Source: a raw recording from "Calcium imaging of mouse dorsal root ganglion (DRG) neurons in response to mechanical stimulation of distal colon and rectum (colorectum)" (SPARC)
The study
The authors remove the mouse colorectum with its spinal nerves and DRGs still attached, keep them in warm Krebs solution, and image whole ganglia while the colorectum is distended, sheared by fluid flow or exposed to chemicals. The aim is to characterize the chemosensitivity of colorectal afferents and locate them among the ganglia.

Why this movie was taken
It is one of many such recordings, here the L2 ganglion of mouse 20201006 (saline group). The file name indicates graded colorectal distension (steps from 15 to 60 mmHg); onset times are not recorded. VGLUT2 sensory neurons express the calcium sensor GCaMP6f (brighter when calcium rises). Only a small share of a ganglion's neurons serve the colon. Left: widefield fluorescence, reduced in size. Right: the same field, aligned, showing each spot's rise over its baseline relative to its surroundings (black none, white 5%), lightly smoothed in space and time. The right panel hides field-wide changes; focus shifts, movement or debris can light it up, and rings or crescents are probably dust. 175 frames, one kept in 7 of 1225, so brief events can be missed. Frame times and scale are unknown; complete recordings of this series last about 30 to 35 s.

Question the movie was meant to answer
Do any neurons in this ganglion change their calcium signal during colorectal distension, and if so, which and when?

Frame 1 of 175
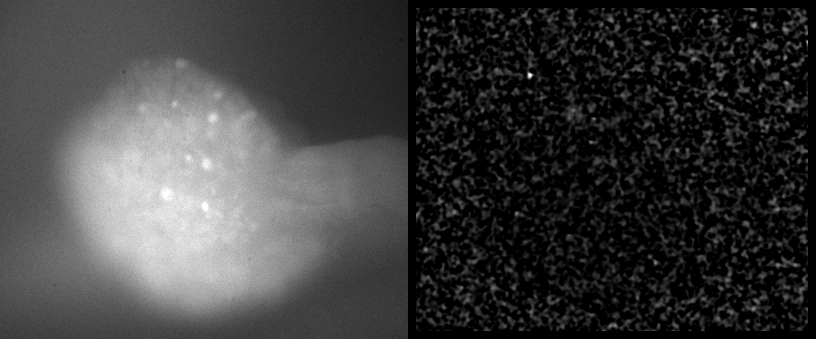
This is a whole L2 dorsal root ganglion, a rounded cluster of sensory cell bodies that narrows into a nerve or root on one side. Each neuron's axon splits, with one branch running to peripheral tissue and the other to the spinal cord. In mice, colorectal afferents sit mainly in L6-S1 (pelvic nerve) and T10-L1 (splanchnic nerve) [PMC6288476]; one tracing study found distal-colon neurons mostly in L6, with fewer in S1 and T13-L1, and listed none in L2 [PMC11263295]. L2 is therefore at the edge of the supply, and few or no neurons here may serve the gut.

When the gut wall is stretched, mechanically gated channels in colorectal endings depolarise them, and spikes travel to the ganglion. Spikes that invade a soma open voltage-gated calcium channels, and GCaMP6f brightens. Distension therefore asks which somata, if any, receive that traffic, and whether low or only high, potentially noxious, pressures recruit them.

At the start the ganglion appears quiet. About a dozen somata stand out against a diffuse glow from deeper, out-of-focus cells, but steady brightness may reflect high sensor expression, resting calcium or poor health rather than firing. The change map is mostly fine noise, with no convincing soma-sized rise. Its one sharp point lies by a dark speck near the ganglion's edge, so it is probably debris. A very faint patch among the upper cells is too weak to call a response.

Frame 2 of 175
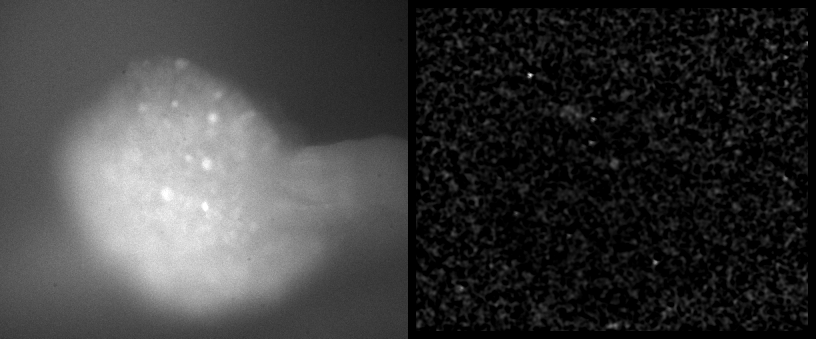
The ganglion still looks at rest, with no neuron showing a clear calcium response. One of the bright somata near the middle now coincides with a very faint, soma-sized spot on the change map. The other bright cells have no matching signal. If real, this would be a small calcium rise in one neuron, perhaps from a few spikes reaching its soma, but it is barely above the noise. A slight focus or position shift could also produce it, since a bright cell against a diffuse background is sensitive to both. It needs to grow or persist over the next frames before it counts.

The faint patch among the upper cells is still there but has not strengthened, and it does not sit squarely on a distinct soma. The sharp points, including the one by the dark speck, are much smaller than a cell body and are probably debris or detector artefacts. Nothing here indicates that distension has recruited an afferent yet.

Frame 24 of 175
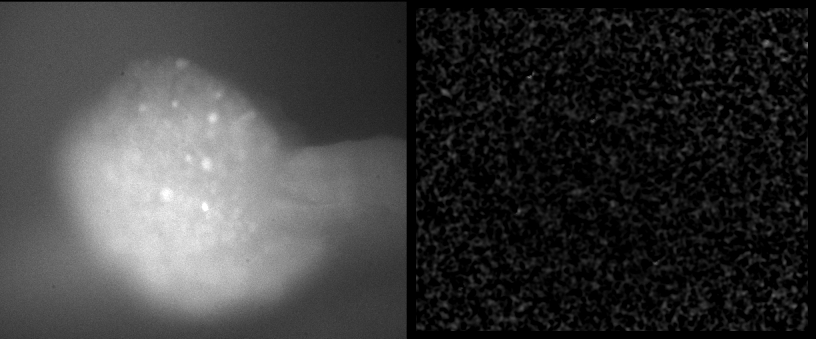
The ganglion is pulled a short way from its starting position between frames 9 and 12, and no neuron visibly responds. It moves by about 1% of its own width and stays there to frame 24, about 2.5 s if the recording has its usual length. A small, held shift like this could be the gut tugging on its nerves as a first, low pressure step begins, but bath flow or a bump would look the same.

The bright somata show no step up during the hold, so if pressure has risen it is below threshold for any afferent in focus, or the spikes are too sparse to raise somatic calcium detectably.

The faint signal on the bright middle neuron fades around the shift, which a slight change in position or focus would also do. The patch among the upper cells fades more slowly and is still faintly there at frame 24, about half its first strength. Both were present before the ganglion moved, so neither began as a distension response. A slow decline could be calcium clearing from a deep cell or gradual focus drift.

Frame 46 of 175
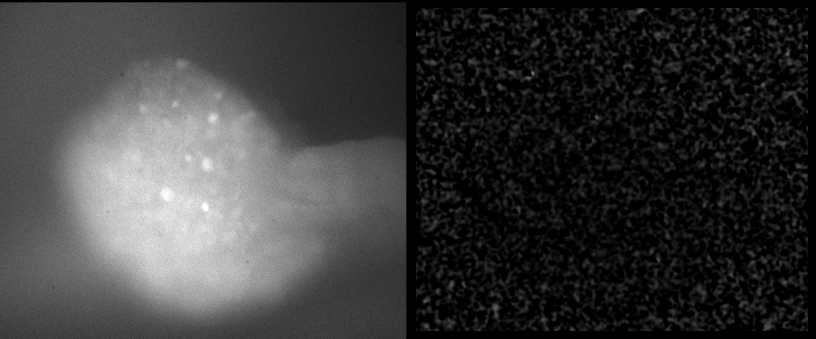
The ganglion relaxes to its starting position at frames 32 to 34, rests there until about frame 40, then is pulled out again by frame 43, and no neuron responds. The first hold therefore lasted about 22 frames, 4 to 5 s if the recording has its usual length. The second pull goes the same way and about 40% further.

Two holds in the same direction, the second larger, are what rising pressure steps would do to a ganglion tethered to the gut by its nerves. A published protocol for this kind of preparation uses 15, 30, 45 and 60 mmHg steps of 5 s each [PMC6513768]. That makes distension the likely driver, although no pressure record shows it.

A few sharp points, including the one beside the dark speck, strengthen together around frames 35 to 39 and shrink to thin crescents by 46. They mark the return to the starting position between the pulls, when the tissue sits differently against fixed dust; they are smaller than a soma and do not report firing.

The bright somata show no rise at the release or at the second pull, and the patch among the upper cells has faded into the noise by frame 33. Any colorectal afferents in focus are still below threshold or firing too sparsely to detect.

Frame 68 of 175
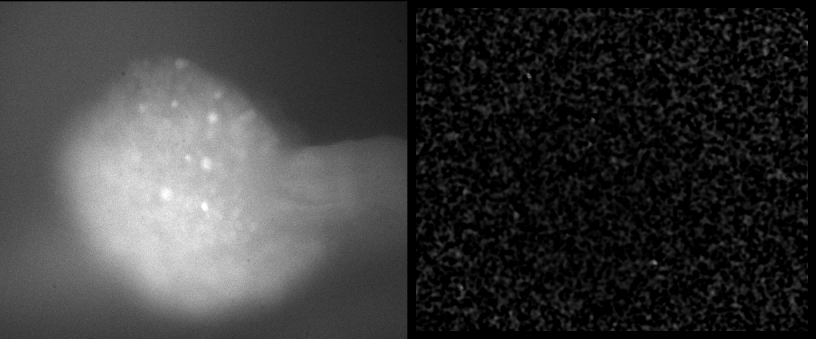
The ganglion stays pulled out through this interval until frame 65, then slides back towards its starting position by frames 67 to 68, and none of its neurons is recruited. This second hold lasts about 24 frames, close to 5 s if the recording has its usual length and much like the first.

Kept frames are then about 0.2 s apart, so sustained firing during a pressure step should span many frames. The bright somata only dim slowly, as bleaching would make them, and none gains a cell-sized rise during the hold or at its release. If this was the second distension step, it argues against a strong tonic response in any well-focused soma, though not against sparse spikes or afferents out of focus.

The sharp points, including the one near the upper edge at frames 57 to 64, sit at or beside small dark specks, one of them outside the ganglion. They shift as the tissue slides back, so they are best explained by tissue moving against fixed dust rather than by neurons.

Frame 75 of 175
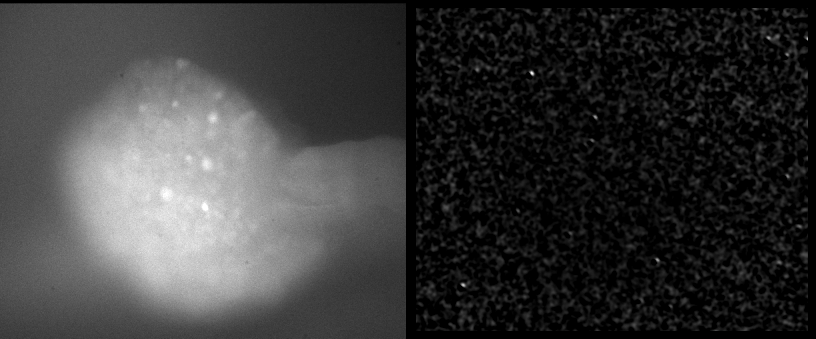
The ganglion is back at its starting position at frames 70 to 73, then is pulled out a third time at frames 74 to 75, further than before, and none of its neurons shows a calcium response. The bright somata show no cell-sized rise through the movement.

Many sharp points light up together, including several over the dark bath beyond the ganglion, where no neuron could produce them. Dark specks slide relative to the tissue, and the points sit where the specks were before. This makes fixed dust a much firmer explanation than synchronous firing.

The pull follows the previous one by 33 frames, as that one followed the first by about 32, and it goes in the same direction but further. A regular, growing series fits rising pressure steps better than bath flow or chance bumps, although pressure was not recorded. If this is the third step, a noxious pressure, high-threshold afferents should brighten over the next frames as spikes load their somata with calcium; so far none has.

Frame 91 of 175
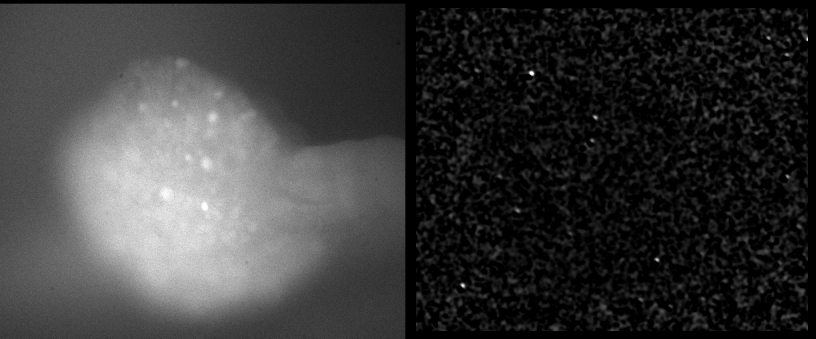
The ganglion's neurons stay silent while the third pull is held, so the test set in the last note comes out negative. None of the bright somata gains a cell-sized rise on the change map through frame 91, and no previously dim neuron emerges beside them.

If the recording has its usual length, the interval covers about 3 s. GCaMP6f typically rises within a few hundred milliseconds of a spike burst, so an in-focus afferent firing briskly should have shown by now. If this is the third pressure step, it recruited no detectable neuron here. That would not be surprising: most L2 neurons serve other tissues, L2 may hold few or no colorectal afferents, and sparse firing or a deep soma could still be missed.

The sharp points stay lit at nearly fixed places, including over the bath. This reflects the ganglion holding its displaced position against the dust, with only a slight further creep, rather than neurons firing tonically. A held pull on the nerves from a distended gut would do this.

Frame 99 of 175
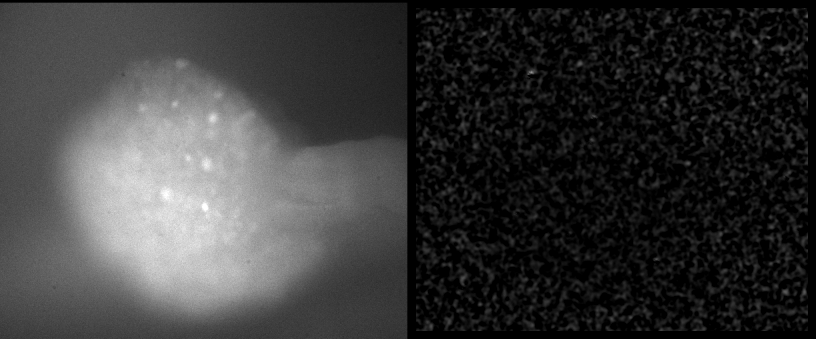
The ganglion springs part of the way back at frames 98 to 99, and its neurons stay silent through this movement too. The sharp points persist until frame 96, weaken at 98 and are almost gone by 99, inside the ganglion and over the bath alike. Calcium clearing from separate neurons would not end so uniformly, and bath has no neurons, so this fits tissue realigning with fixed dust.

This third hold began abruptly at frames 74 to 75 and lasted about 25 frames, 4 to 5 s if the recording has its usual length, like the two before it. Three holds of matching length and growing size read as mechanical steps, and pressure steps passed along the nerves are now the likeliest cause, though unproven.

No visible L2 soma responded during the hold, and none shows an off-response at release so far. The bright somata show no rise above their resting glow.

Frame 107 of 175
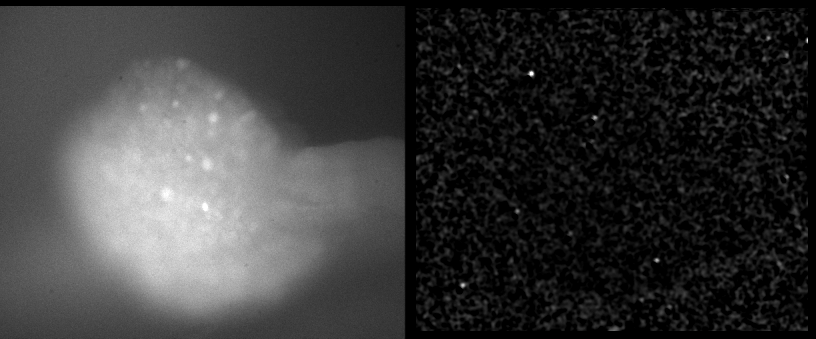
The ganglion rests, still slightly displaced, until about frame 105, then is pulled out a fourth time by frame 107, and no neuron responds. During the rest the change map is almost blank, with no bright soma rising, so the missing off-response is now better supported: release of the third hold drew no visible delayed firing.

At frame 107 sharp points return together at the upper edge, inside the ganglion and over the bath, at the same specks as before. Synchronous afferent firing would light somata, not these specks, so this again reads as tissue sliding against fixed dust.

The four pulls begin about 32 to 33 frames apart, roughly 6 s if the recording has its usual length, and each goes further than the last. Four rising 5 s steps with short rests match the published distension protocol for this kind of preparation [PMC6513768]. A second recording of this ganglion and one of a T12 ganglion from another day, both distended, move at nearly the same frames, while a recording with fluid flow along the gut lining shows no such steps. Gut pressure is therefore the likely drive, rather than spontaneous contractions or perfusion. If this is the highest step, high-threshold afferents should brighten over the next few frames.

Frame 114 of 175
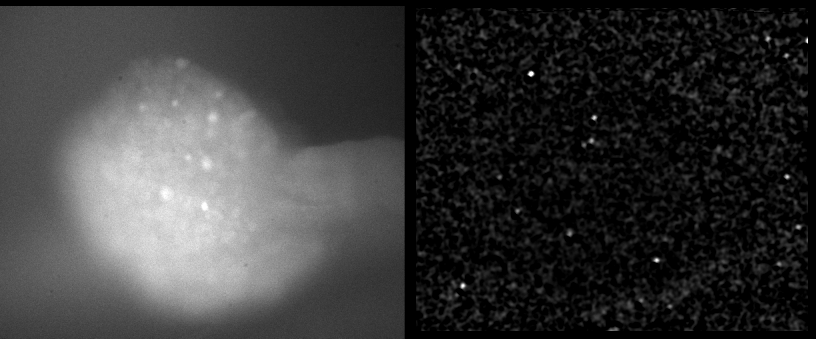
The fourth pull, the largest, is being held and deepens slightly, but it has recruited no visible neuron. From frame 107 to 114 none of the bright somata gains a cell-sized rise. That covers a little over 1 s if the recording has its usual length, so brisk firing in an in-focus afferent should already be loading its soma with calcium.

A small point does strengthen among the upper-middle cells, and another appears lower in the ganglion. Neither sits squarely on a distinct soma, both are smaller than one, and they rise alongside points over the neuron-free bath. They are therefore better explained by tissue sliding further past fixed dust than by newly active afferents.

A quick shift followed by slower creep is what nerve and connective tissue yielding under a steady pull would do, and a slow further rise in gut pressure or volume would look similar. Slowly recruited high-threshold afferents could still appear.

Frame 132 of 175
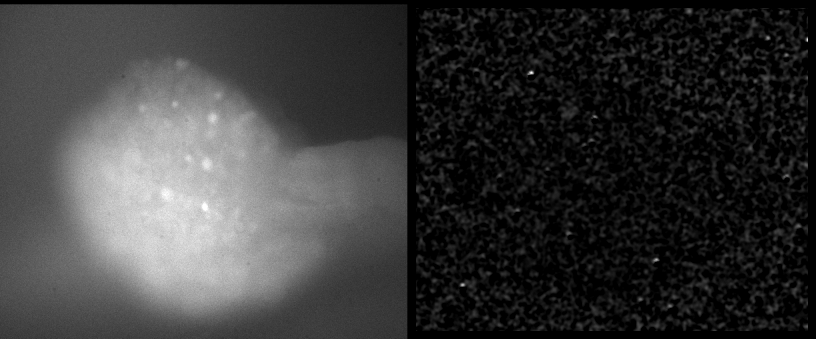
The ganglion stays pulled out until about frame 130, then slips back most of the way by frame 132 to 133, and no neuron clearly responds at any stage. The points over tissue and bath dim together into thin crescents, as expected if tissue is realigning with fixed dust rather than calcium clearing from separate cells. The pull had crept slowly further throughout the hold, as tissue yielding under a steady load would.

This fourth hold lasted about as long as the others, 4 to 5 s if the recording has its usual length, and reached about 3% of the ganglion's width, against about 1% for the first. If the holds are the pressure steps, even the highest recruited no bright soma. Two of the brightest somata instead dim by about 1% against their surroundings during the hold, and a cell at the ganglion's edge by about 2 to 3%. That is the opposite of calcium entry and fits a slight tilt or focus change in the pulled tissue.

A faint patch, somewhat larger than a bright soma, emerges among the upper cells and is clear by frame 132. It had been rising slowly in the last part of the hold, so it is not simply produced by the release. It is far below the 5% ceiling and still only a candidate.

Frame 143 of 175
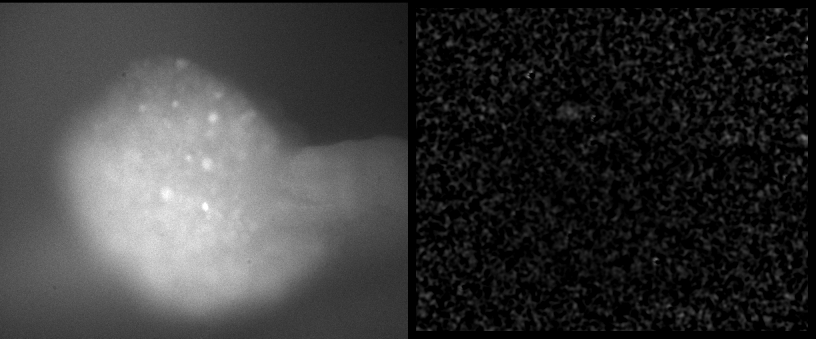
One possible responder now deserves attention: a faint signal among the upper cells, which stays visible through frames 136 to 137 and strengthens to frame 143 while the sharp dust points stay weak. It amounts to a rise of about 1.2 to 1.4% over its level earlier in the recording, and it no longer follows the movement, since the ganglion has almost stopped shifting.

The patch lies between two bright upper somata rather than on either, and is about one and a half to two times as wide as a bright soma. A dim or deep neuron blurred by depth could look like this if modest firing were slowly loading its soma with calcium. It was already climbing before the ganglion was released, so a pure off-response is unlikely; slow build-up during the last step, outlasting it, would fit better. However, the same spot was similarly bright in the first frames, before any pull, so distension is not needed to light it. Slow focus drift could also produce it.

The other bright somata show no comparable rise. Continued growth, or a smooth decay while the tissue stays still, would favour real calcium entry.

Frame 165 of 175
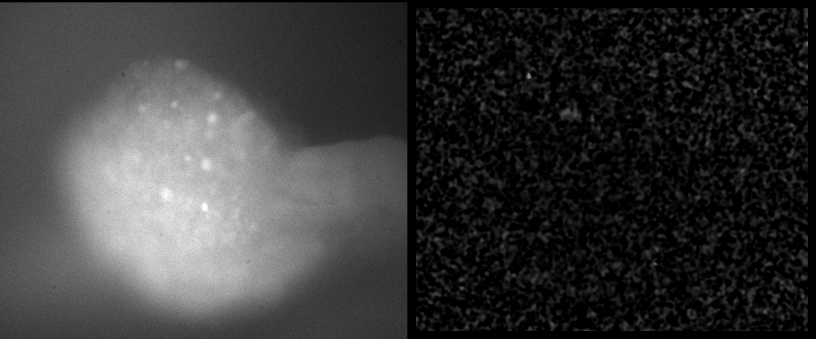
The upper-cell candidate persists at a nearly constant level from frame 143 to 165, with only small fluctuations and neither the growth nor the smooth decay that would clearly favour calcium entry. It keeps its place while the ganglion drifts only slightly, so it is not tissue passing over dust. Low-rate firing in a dim or deep neuron could hold calcium slightly raised for these 4 s or so. A small lasting focus change would look the same, and some bright somata have grown slightly sharper and others blurrier over the recording, so focus has probably drifted. No distinct soma brightens there, and the same place was lit before the first pull, which weakens a link to the displacements.

The other somata show no rise, and the dust points stay weak. The ganglion makes no fifth shift, although repeating the earlier interval would have brought one near frame 140. Four growing pulls followed by rest is what a four-step distension series would give, and argues against regular perfusion cycles.

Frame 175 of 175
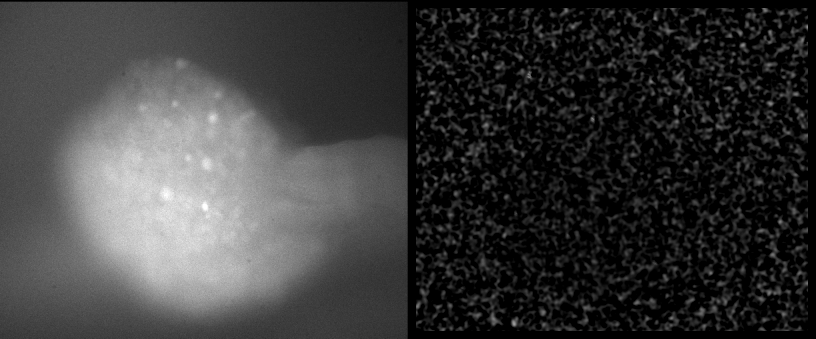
The recording ends with the ganglion relaxed most of the way back and no convincing responder. The upper-cell candidate weakens from about frame 167 by roughly a third but can still be traced to about frame 174. A soma slowly clearing calcium could fade like this, but so small a signal, without a distinct brightening cell, fits slow focus change at least as well. The final frame's stronger grain covers neuron-free bath as well as tissue, so it is not a burst of activity; it probably reflects less smoothing at the recording's end.

For the question asked, no L2 neuron shows a clear calcium response during or after any of the four held displacements, which are probably the pressure steps. L2 may contain few or no colorectal afferents; any present may have been out of focus, below threshold, or firing too sparsely to load their somata. This shows no detected response, not that L2 lacks distension-sensitive afferents.

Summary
In this preparation, colorectal stretch should depolarise sensory endings and send spikes along spinal nerves to the ganglia. Spikes that invade a soma admit calcium, and GCaMP6f brightens. Here about a dozen bright somata only dimmed slowly, by 2 to 5% in the four brightest measured, as bleaching would do, and no distinct soma gained a clear calcium rise.

The main visible event was mechanical. The ganglion was pulled in one direction four times, at about frames 10 to 32, 41 to 65, 74 to 98 and 107 to 130, each time further: about 1, 1.2, 2 and 3% of its own width. Each hold lasted 4 to 5 s if the recording has its usual length, with short rests between, and no fifth pull followed. Sharp signals rose and fell with these shifts, even over neuron-free bath, so they are tissue moving past fixed dust. A weak patch among the upper cells was present at the start, faded by frame 33, rose slowly from about frame 120, stayed near 1% above its earlier level from 132 to 165, and weakened towards the end.

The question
No neuron shows a convincing calcium change, so there is no responder or response time to report. The four growing holds match a published protocol of 15, 30, 45 and 60 mmHg steps of 5 s [PMC6513768]. Other distension recordings of this series also move in growing steps, two of them at nearly the same frames, while one with fluid flow along the gut lining does not. The holds therefore probably mark the pressure steps, although no pressure record confirms it. A sustained, step-locked rise of more than about 1% in a well-focused soma should have been seen in any hold or after it; two somata in a T12 recording of this series brighten plainly on the same kind of map. A silent L2 is plausible: colorectal afferents sit mainly in L6-S1 and T10-L1 [PMC6288476], and one tracing study lists none in L2 [PMC11263295]. The upper-cell patch is the only candidate, and a weak one. Deep neurons, sparse firing, brief events between kept frames, or a rise shared across the field could be missed.

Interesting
1. The ganglion's position acts as a crude record of the stimulus: four held pulls, growing in size and about 33 frames apart. Distended gut probably drags on its nerves. I am confident of the movement and its grading, fairly confident of the cause. Track displacement against pressure and gut diameter, then repeat with the nerve anchored between gut and ganglion, also asking whether the pull itself excites axons.

2. The upper-cell patch is real as a signal but not as a response. It is wider than a bright soma, was lit before the first pull, faded, then rose during the fourth hold and outlasted it. It could be a dim or deep neuron with sparse ongoing activity. Confidence is low; focus change is at least as likely. Image that depth confocally at full frame rate, with repeated distensions and spike block.

3. A few somata glow steadily far above their neighbours. They may differ in sensor expression, resting calcium, depth or health. The contrast is certain, its cause unknown. Compare calcium-independent fluorescence or calcium lifetime, test viability, and check whether each cell responds to nerve stimulation or potassium.

